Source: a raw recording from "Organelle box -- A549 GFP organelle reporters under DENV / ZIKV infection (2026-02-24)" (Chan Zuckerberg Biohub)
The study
Live A549 human lung adenocarcinoma cells, each well carrying one GFP-tagged organelle marker, were imaged in 3D every 6 h on a spinning-disk confocal, either uninfected or infected with dengue or Zika virus. The collection allows organelle reporters to be compared across conditions; for this marker it has 9 dengue fields (well C4), 9 Zika fields (D4) and 17 uninfected fields (A4, B4).

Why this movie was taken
It is one field of dengue well C4, not chosen for what it shows. Left panel: GFP-ATG101, a marker for autophagosome formation sites, as the archive's maximum projection, which may not span the cells' whole depth; gamma 0.7, fixed contrast, brightest parts may saturate. Right panel: label-free phase of the same field, one plane. Scale 0.352 µm per pixel. Four frames, at 0, 6, 12 and 18 h after the first; filming began a few hours after virus was added, exact delay and dose not given. No channel reports which cells are infected. Cells can move, divide or detach unseen between frames. No correction for bleaching, drift or focus was added. Fields of one well may overlap and are not independent replicates.

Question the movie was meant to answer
Do the distribution and brightness of GFP-ATG101, and the cells' number and shape, change over 18 h in a dengue-treated well, and if so how?

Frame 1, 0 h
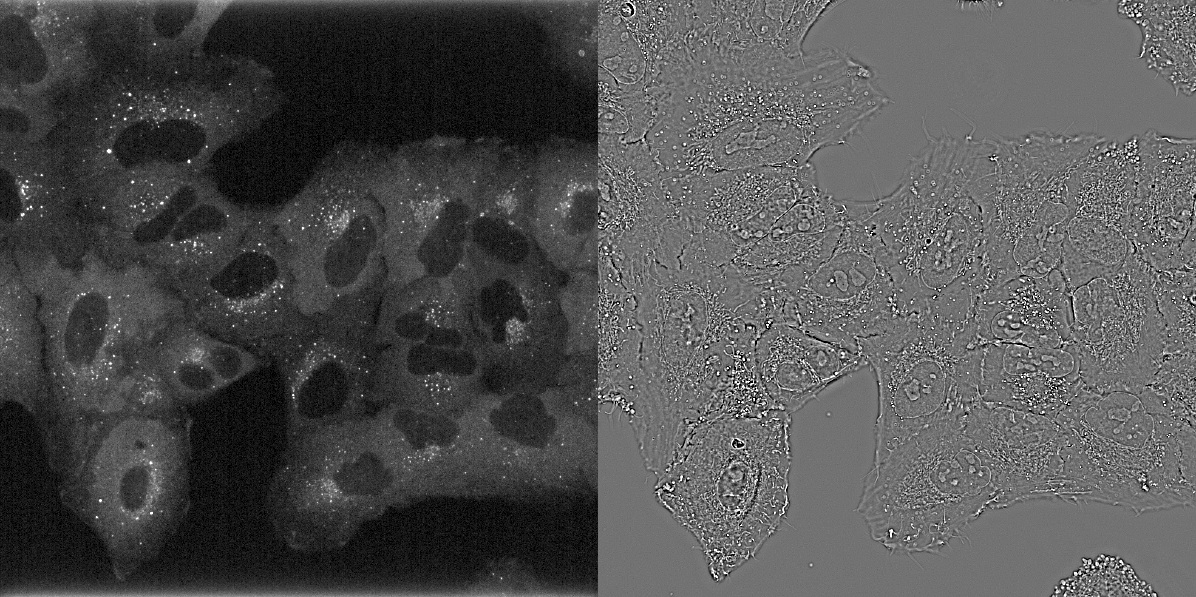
These A549 lung epithelial cells carry GFP-ATG101, a subunit of the autophagy-initiating ULK1 complex along with ULK1/2, ATG13 and FIP200. In other work, ATG101 binds and stabilises ATG13 [PMC3330011], and starvation or stress gathers the complex from the cytosol onto sites near the ER, where it recruits the machinery that builds autophagosomes. Dengue replicates in invaginations of the ER and can stimulate autophagy, including the breakdown of lipid droplets in liver cells [PMC3185800]; in A549 cells too, dengue 2 has been reported to raise LC3-II and autophagic vesicles [PMC8540618]. Its protease can also cut an ER-phagy receptor [PMC13392929], so an effect in either direction is possible. The series asks whether this pool redistributes as infection proceeds.

At this first time point, already some hours after virus addition, the cells hold ATG101 in two pools: a diffuse cytoplasmic one, largely excluded from nuclei, and small puncta concentrated beside them. Several cells pack puncta into a tight juxtanuclear cluster, one lying in a deep nuclear indentation, probably the centrosome–Golgi region; others scatter them around the nucleus. The puncta may be initiation sites, but one frame cannot separate these from reporter on other vesicles or lysosomal autofluorescence, nor measure autophagic flux.

Most cells are flat and joined in sheets, with thin, spread margins at open gaps and visible nucleoli, so the sheet shows no widespread rounding. Puncta and diffuse signal already differ between neighbours, and without a viral marker that variation cannot be assigned to infection.

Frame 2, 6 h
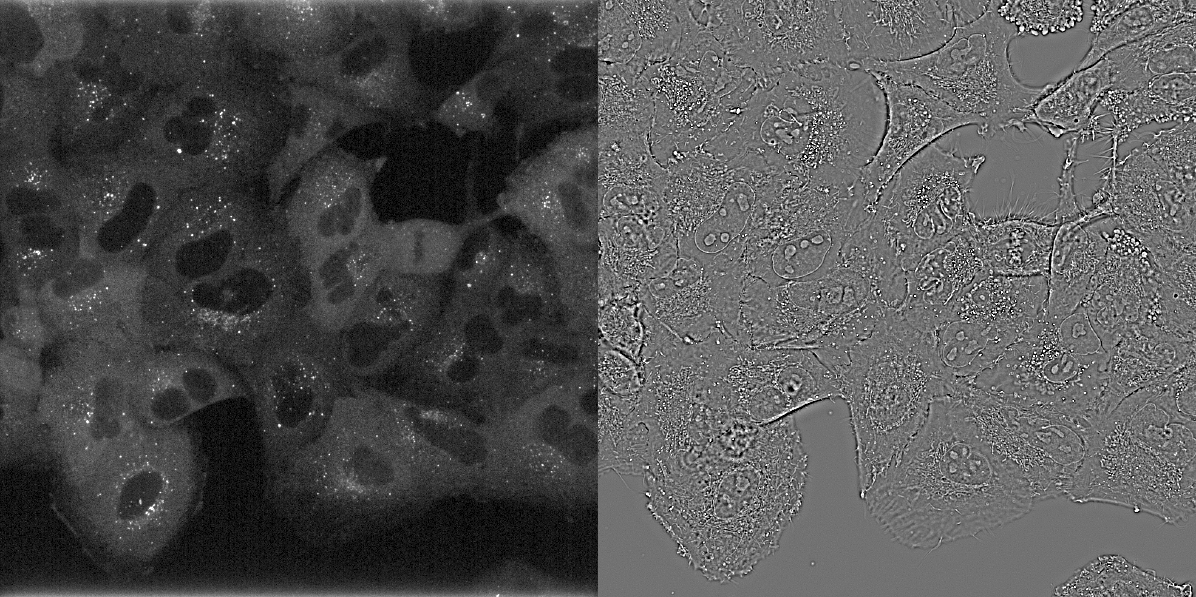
The cells are still growing and closing the gap: in 6 h, spreading, migration and probably division have cut the open space above the sheet from about 5,000 to 2,000 µm² within the field. Cells stretched across it, with taut concave edges and thin processes, divide the remainder into two main holes. Along the lower margin cells keep broad, thin lamellae, so the culture shows no widespread rounding or loss. At the opposite side of the field two thick, apposed cells have appeared, one almost without puncta; they may be rounding or dividing.

Beside the larger hole, one cell is in mitosis. Its chromosomes form a narrow bar, about 3 by 10 µm, that excludes GFP-ATG101, consistent with a metaphase plate seen edge-on, while the reporter fills the rest of the cell evenly, with almost no bright puncta. Using short-lived ATG13 and WIPI2 puncta, other work finds that CDK1 represses autophagosome initiation in mitosis [PMC7138195]; another study instead reports that CDK1 phosphorylation of ULK1–ATG13 promotes mitotic autophagy [PMC7282624]. Repressed initiation could explain the missing puncta; dispersal of perinuclear organelles is another possibility. Two neighbours with lobed nuclei are brighter than most of the sheet, though dimmer than the mitotic cell, and retain puncta; thickness or expression could explain the brightness.

Elsewhere ATG101 puncta remain perinuclear and vary between cells, with no field-wide gathering or loss attributable to dengue.

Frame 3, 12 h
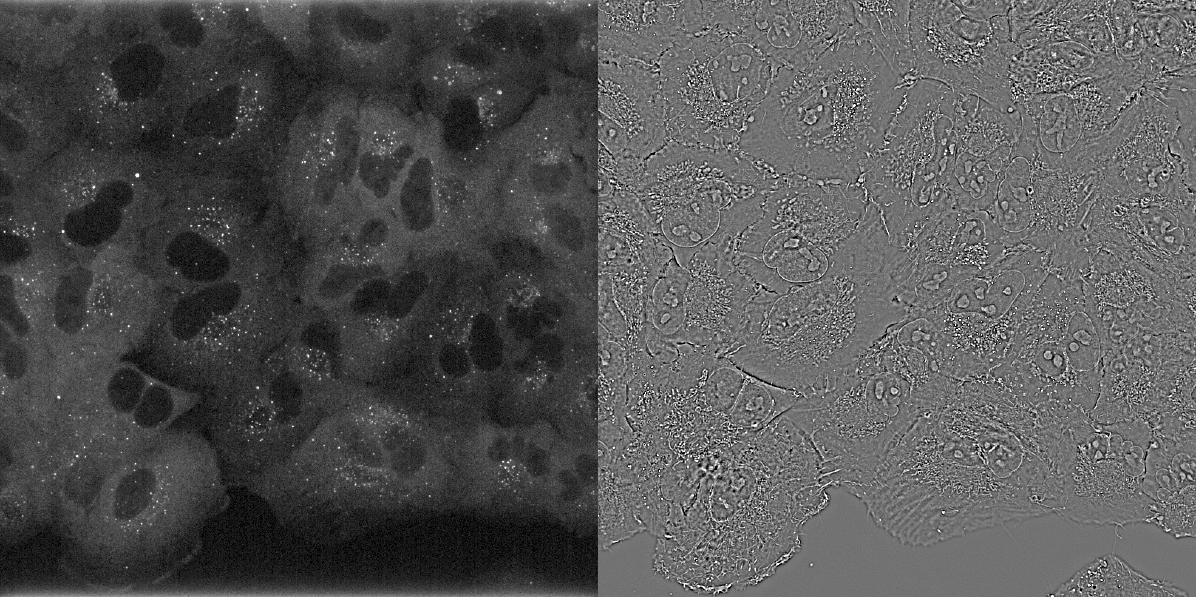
The sheet has finished closing its internal gap, and the dividing cell appears to have completed mitosis. Where the metaphase cell and hole were, cells now meet, and two interphase nuclei, one lobed and one elongated, lie in similarly bright cytoplasm. They are probably its daughters, though a 6 h interval cannot prove lineage. ATG101 puncta are again clustered beside the lobed nucleus, with fewer near the elongated one. If these are the daughters, puncta loss was a reversible feature of mitosis, fitting release of a mitotic block on initiation or perinuclear organelles regathering.

Cells along the lower margin are also filling the notch between them with broad lamellae: most of it closes in this interval, from about 1,200 to 400 µm², so growth and migration continue without widespread rounding or detachment. The cytoplasm of the presumed daughters is somewhat dimmer than that of the metaphase cell, probably because they flattened into the gap; bleaching is unlikely to be the main cause, since the typical signal across the sheet has not fallen.

Next to the notch, the cell at the lower-left edge and its compact, two-nucleus neighbour hold fewer or dimmer puncta beside their nuclei than before. This is a local change in a few cells. Elsewhere puncta remain perinuclear and uneven, and lobed nuclei were already present earlier. Nothing yet indicates a field-wide ATG101 response to dengue.

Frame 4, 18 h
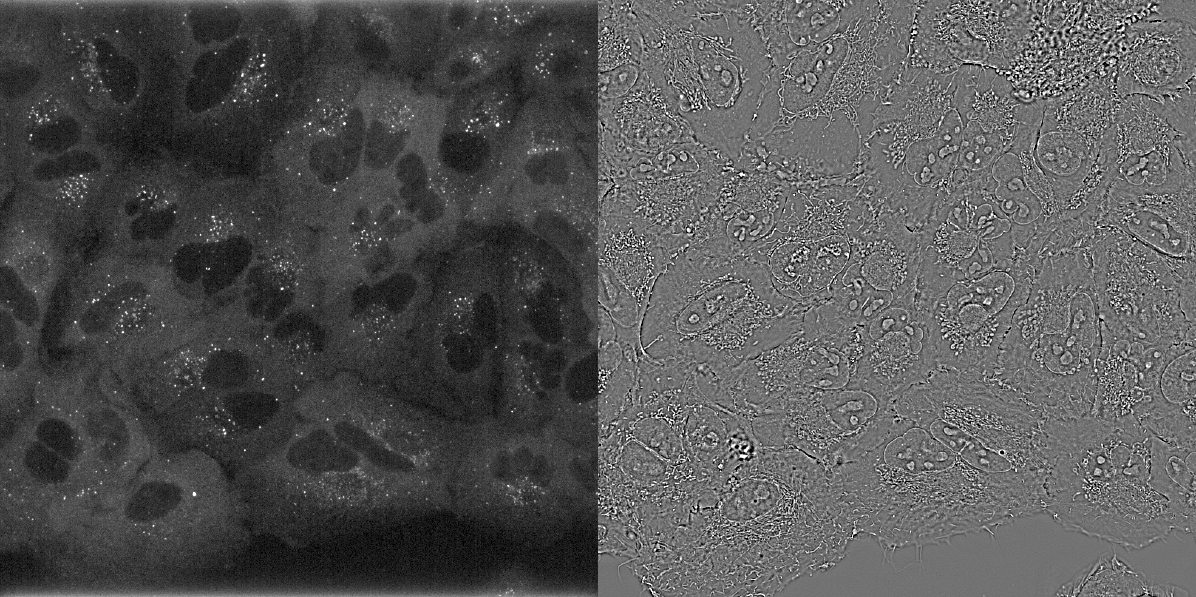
The cells stay adherent and motile to the end, with no field-wide ATG101 response. The last remnant of the notch in the lower margin has filled, leaving a more continuous edge, and nuclei have shifted among neighbours. A compact cell with two closely apposed nuclei appears to have moved off the margin and flattened into the sheet, if it is the same cell. Its diffuse signal has not dimmed, so the reporter level is maintained as the cell spreads, but no tight puncta cluster lies beside its nuclei.

ATG101 remains diffuse with perinuclear puncta. Several clusters sit in nuclear indentations or among lobes, consistent with organelles around a centrosome–Golgi region pressing into the nucleus. The cell at the lower-left edge continues to lose its already thinned puncta arc, from about 23 detectable puncta near the nucleus to 7. One remaining spot is large, about 1.3 µm across, possibly an aggregate, lysosome or fused compartment; spots of that size were present in other cells from the first frame, so it is not a new kind of structure. If it is the same cell, this is a single-cell change.

A coarse, granular patch near the top right, in phase, is probably a thick or rough-surfaced cell lying on or in the sheet; cells with ordinary nuclei and puncta lie at that place in the ATG101 image. Granular cells stood at the field edges earlier and occur in uninfected wells, so it is not evidence of viral damage. Infection may be sparse, early or without effect on ATG101; without a viral marker, infected cells cannot be singled out.

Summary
ATG101 belongs to the ULK1 complex, which in other work moves from the cytosol to sites near the ER to start autophagosome formation. At 0 h these A549 cells hold a diffuse cytoplasmic pool, largely excluded from nuclei, plus perinuclear puncta, some in tight juxtanuclear clusters. Both pools persist to 18 h. The larger change is in the sheet. Cells spread, migrate and probably divide into open space, raising cover from about 74% to 97% of the field. The upper gap shrinks to two main holes by 6 h and closes by 12 h; the lower notch fills mostly between 6 and 12 h and is gone by 18 h. A metaphase-like cell beside the hole at 6 h has almost no bright puncta; at 12 h interphase cells, probably including its daughters, occupy that place with puncta. Their cytoplasm is somewhat dimmer than the mitotic cell's, as expected when a thick cell flattens. No sustained rounding or widespread detachment appears. Puncta may include initiation sites, other vesicles or autofluorescence, so autophagic flux remains unknown.

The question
Partly answered. ATG101 stays diffuse with uneven perinuclear puncta, and there is no field-wide gathering, dispersal or brightening. Detected puncta per 1,000 µm² of cells go 17, 15, 15 and 16 at 0, 6, 12 and 18 h, and the median cell signal stays within about 5% of its starting value, which argues against strong bleaching. Three uninfected fields start at 16 to 19 and end at 12 to 15; two other dengue fields stay at about 15 to 19. So a modest fall is not special to dengue, and these few fields from shared wells show no large dengue effect but cannot exclude a small one. Nuclei in view rise from roughly 25 to 40 by 12–18 h, counted by eye with lobed nuclei ambiguous; division and migration from outside cannot be separated. Cells become more confluent and stay flat. Whether infected cells respond is not answered: no channel marks them, infection may be sparse or early, and 6 h gaps hide brief responses.

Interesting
1. A compact cell at the lower notch keeps two apposed nuclei, apparently in all four frames, and they look roughly half again as large in area by 12 h while its diffuse signal does not fall. Its tight puncta cluster at 0 h shrinks and is gone by 12 h. It may have failed cytokinesis, though flattening would also enlarge nuclei, and a thin boundary between them could be missed. Fairly sure it is one cell to 12 h, less sure at 18 h; unsure of cause. Test with membrane and DNA labels and faster imaging.

2. Several nuclei are lobed or rosette-like, often with ATG101 puncta in the indentations (0, 12 and 18 h). Uninfected fields show similar nuclei, so dengue is not needed. The centrosome–Golgi region may press into the nucleus, or mitotic errors may have made the lobes. The association is moderately clear; its cause is not. Label lamin, centrosomes and Golgi.

3. The lower-left edge cell loses its puncta arc gradually, from about 36 detectable puncta near the nucleus at 6 h to 23 at 12 h and 7 at 18 h, when one large bright spot remains. Similar large spots occur in other cells from 0 h, so the loss is the more notable part. It could reflect less initiation, scattering of organelles, or puncta lying outside the projected depth. Low confidence, one cell. Test with LC3, p62 and LAMP1, bafilomycin, and viral NS3 or double-stranded RNA staining.

